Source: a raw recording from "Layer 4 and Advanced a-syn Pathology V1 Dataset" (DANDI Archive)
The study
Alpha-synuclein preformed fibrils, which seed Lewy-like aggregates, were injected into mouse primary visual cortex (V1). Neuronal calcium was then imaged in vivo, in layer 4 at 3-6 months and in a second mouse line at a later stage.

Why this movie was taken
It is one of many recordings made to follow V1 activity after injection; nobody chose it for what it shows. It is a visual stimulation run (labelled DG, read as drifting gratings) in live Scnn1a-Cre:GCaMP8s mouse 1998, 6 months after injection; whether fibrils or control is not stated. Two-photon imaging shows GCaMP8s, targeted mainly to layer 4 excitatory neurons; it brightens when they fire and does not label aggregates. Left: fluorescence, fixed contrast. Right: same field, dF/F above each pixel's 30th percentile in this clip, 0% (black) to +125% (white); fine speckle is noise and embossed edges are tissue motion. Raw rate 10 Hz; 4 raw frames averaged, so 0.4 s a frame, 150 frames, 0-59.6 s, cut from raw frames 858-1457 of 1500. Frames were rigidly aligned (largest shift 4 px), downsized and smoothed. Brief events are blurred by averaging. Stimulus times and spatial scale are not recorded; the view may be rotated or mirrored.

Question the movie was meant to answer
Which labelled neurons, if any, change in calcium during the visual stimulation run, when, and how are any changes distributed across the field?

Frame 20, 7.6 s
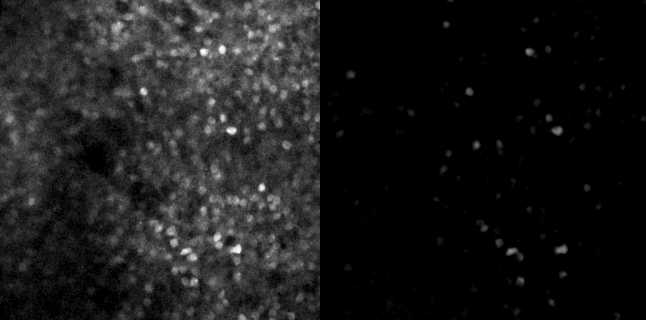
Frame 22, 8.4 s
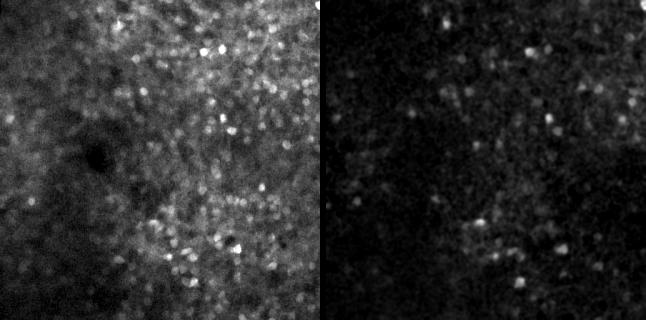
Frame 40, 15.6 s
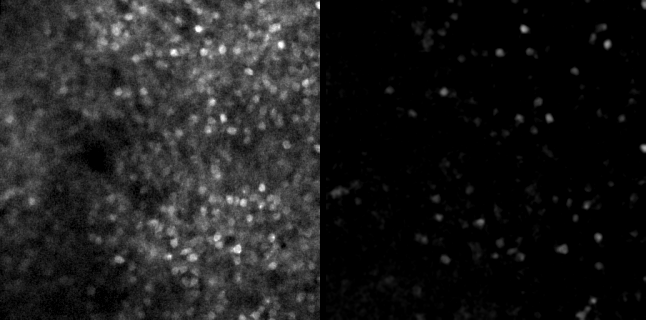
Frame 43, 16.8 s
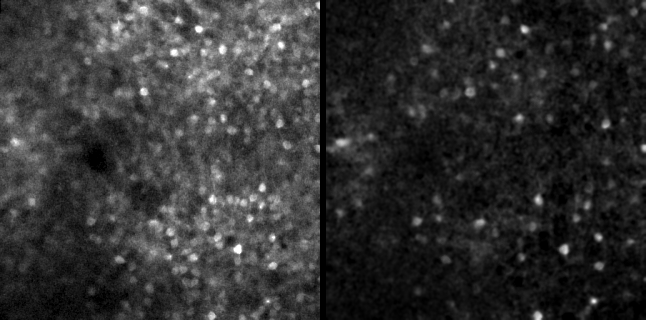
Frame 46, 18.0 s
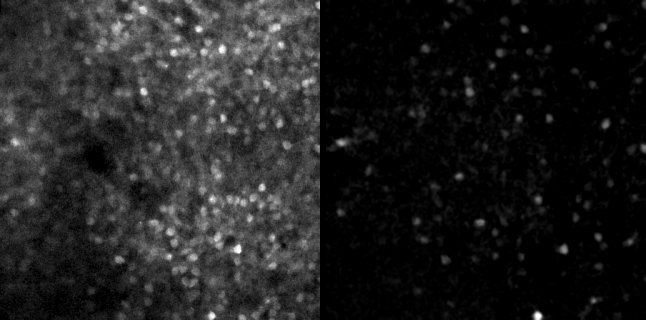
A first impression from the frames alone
Two members of the early group become dark discs for many seconds, then reactivate together from about 47.6 s. Seen: two somata bright at 1.6 s appear at matching positions as distinct dark discs at 28.8-32.4 s, before the tissue moves, and still at 35.6-38.8 s. Both are above baseline again from 47.6 s to about 55-56 s, one reaching the display limit. Inference: because they return at the same place after the movement, they were probably not lost from the plane. This would settle, for these two cells, an ambiguity left open in notes 10, 14 and 15: the dark phase would be loss of firing while surrounding processes took up calcium. Prolonged quiet followed by joint return could reflect shared tuning to a rarely shown grating, active suppression by interneurons, or a slow change in excitability. Matching was by eye on the contact sheets, and the darkness is relative to a 30th percentile that their active periods may raise.

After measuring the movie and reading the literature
Two quiet neurons look dark beside glowing surroundings
Two nearby nerve cells that were active early and late in a one-minute clip looked like dark holes in between largely because they were back near their resting brightness on a display with a raised zero point and a brighter surround, and they did not clearly restart together.

The question was whether two neurons of an early active group truly go dark and then restart together. The decisive tests, alignment to stimulus identity and the full raw recording, could not be run, so any cause is untested.

Seen. For 2 of 2 cells the match by eye is right: centroids agree within half a pixel and early and late shapes correlate at 0.99 and 0.97, with at most one pixel of in-plane movement. The bright spots below the discs are different somata, visible beside them.

The depth of the discs is largely a display matter. The right panel is zeroed at each pixel's 30th percentile within a 60 s excerpt. Both cells are active for about a third of it, against a field median of 9%, so their zero lies above rest. At 28.8-32.4 s they are 8.7% and 13.5% below that zero, yet only 0-2% below their lowest earlier ten-frame stretch, while the surround is up. Thus percentile projection and excerpting could produce most of the effect; four-frame averaging could not, but hides brief events.

Measurements against this reading count. B is 7.9% below its lowest stretch once later frames are included, because its later floor is raised. A is about 7% below its earlier minimum at 35-39 s after neuropil regression. The account also does not extend to all discs: across six movies 53 of 107 disc cells sit within 2% of their own floor and 40 of 107 lie at least 5% below. A percentile sweep I first used (34, 7, 2 cells) is partly circular and is withdrawn.

The joint return is not established. B first reaches half-maximum at 37.6 s, also in its half away from the bright neighbour, whereas A does so at 44.8 s. Yet B dips and rises again at 44.4 s, near A's rise, and the two are each other's best partner (r=0.74, beyond all 149 circular shifts). Such pairs are common here: 43 mutual-best pairs, 35 at least as correlated. Only 2 of 11 early-group cells were active late, versus 7 of 29 local others (Fisher p=1), and 4 field cells were active early and late against 7.6 expected. Their quiet periods are shorter than the median active cell's.

Inferred. Intermittent firing, with or without shared grating preference, under a brightening surround is sufficient. Grating-driven neuropil in V1 is known (PMC5519560) and so is weak clustering of tuning (PMC4974656). Nothing general is left as new. Slight suppression below rest stays open at about one in ten. Treatment is unrecorded, so no link to synuclein can be drawn.

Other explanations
1. Active suppression below rest. For: A's corrected 7% dip; B's 7.9% deficit against later frames; two adjacent somata flare then. Against: uncorrected values are within 0-2% of the earlier floor; correction slope (0.56-0.72) is uncertain; B is rising by 37.6 s. About 0.12.

2. Axial shift. For: image similarity falls slightly after 34.4 s and stays lower; both later floors are raised, against the field. Against: discs precede that step, and shape and position are unchanged. About 0.06. A slow rise of the floor itself (excitability or residual calcium) is equally untested.

3. Different cells before and after: centroids and patches exclude this in practice. About 0.01.

4. Specific joint return of a pair. For: r=0.74, 0.73 with the field mean removed; A and B are each other's best partner; none of 149 circular shifts reached it (max 0.72); B's second rise at 44.4 s is next to A's 44.8 s; r=0.84 within 47.6-60 s. Against: B's first rise is 7 s earlier; 43 mutual-best pairs exist and 35 have r at least as high; 315 pairs reach r>=0.74 in the field; 2 of 11 early-group members are late-active versus 7 of 29 other local cells (Fisher p=1); 4 cells field-wide are active early and late, with 7.6 expected by chance. All 4 of those are quiet in between, A and B among them. Pair chosen post hoc. About 0.1.

5. Chance overlap of intermittently active cells, with no shared cause: about 0.35.

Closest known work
Nearest opened: PMC5519560. Neuropil in mouse V1 layer 2/3 is strongly and reliably driven by moving gratings, with dF/F generally stronger than that of adjacent somata; an annulus and a contamination scale of typically 0.6 are used for correction. Same: quiet somata in a brightening surround. Differs: layer 2/3, OGB/GCaMP6s, and no dark discs or such a pair in the passages read. What is left as new here is only two cells' time courses in one clip; no new principle.

PMC8032960 (opened): the choice of F0 changes interpretation of calcium data. Same: baseline-choice class of artefact. Differs: rats after cocaine self-administration, other F0 methods.

PMC4974656 (opened): tuning similarity is weakly clustered in mouse V1 (length constant about 38 um). Same: nearby cells can share tuning. Differs: known stimuli; here scale and stimulus are unknown.

PMC8643497 (opened): fibril seeding gives hyper-reactivity in S1. Differs: S1 layer 2/3, whisking, 9 months.

PMC7092962 (abstract only): V1 responsiveness to gratings increases toward layer 4.

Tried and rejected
- Confusing each disc with the bright soma about 10 px below: rejected.
- B's rise at 37.6 s as bleed from that neighbour: the far half of B rises at the same time (+45% at 37.2-38.4 s), and the neighbour rose earlier, at 32.4 s, so bleed does not explain it.
- Dim neighbour at about (x175, y229), active near 42 s: does not explain A's plateau.
- Permanently dark spot near (x231, y240): not one of the discs.
- Unusually long quiet phase: A 14.8 s and B 12.8 s, below the median 17.6 s of 93 active cells.
- My own earlier tests withdrawn: scattered-frame floor (biased) and percentile sweep (partly circular); replaced by contiguous windows.
- Not possible: stimulus alignment, full raw recording.

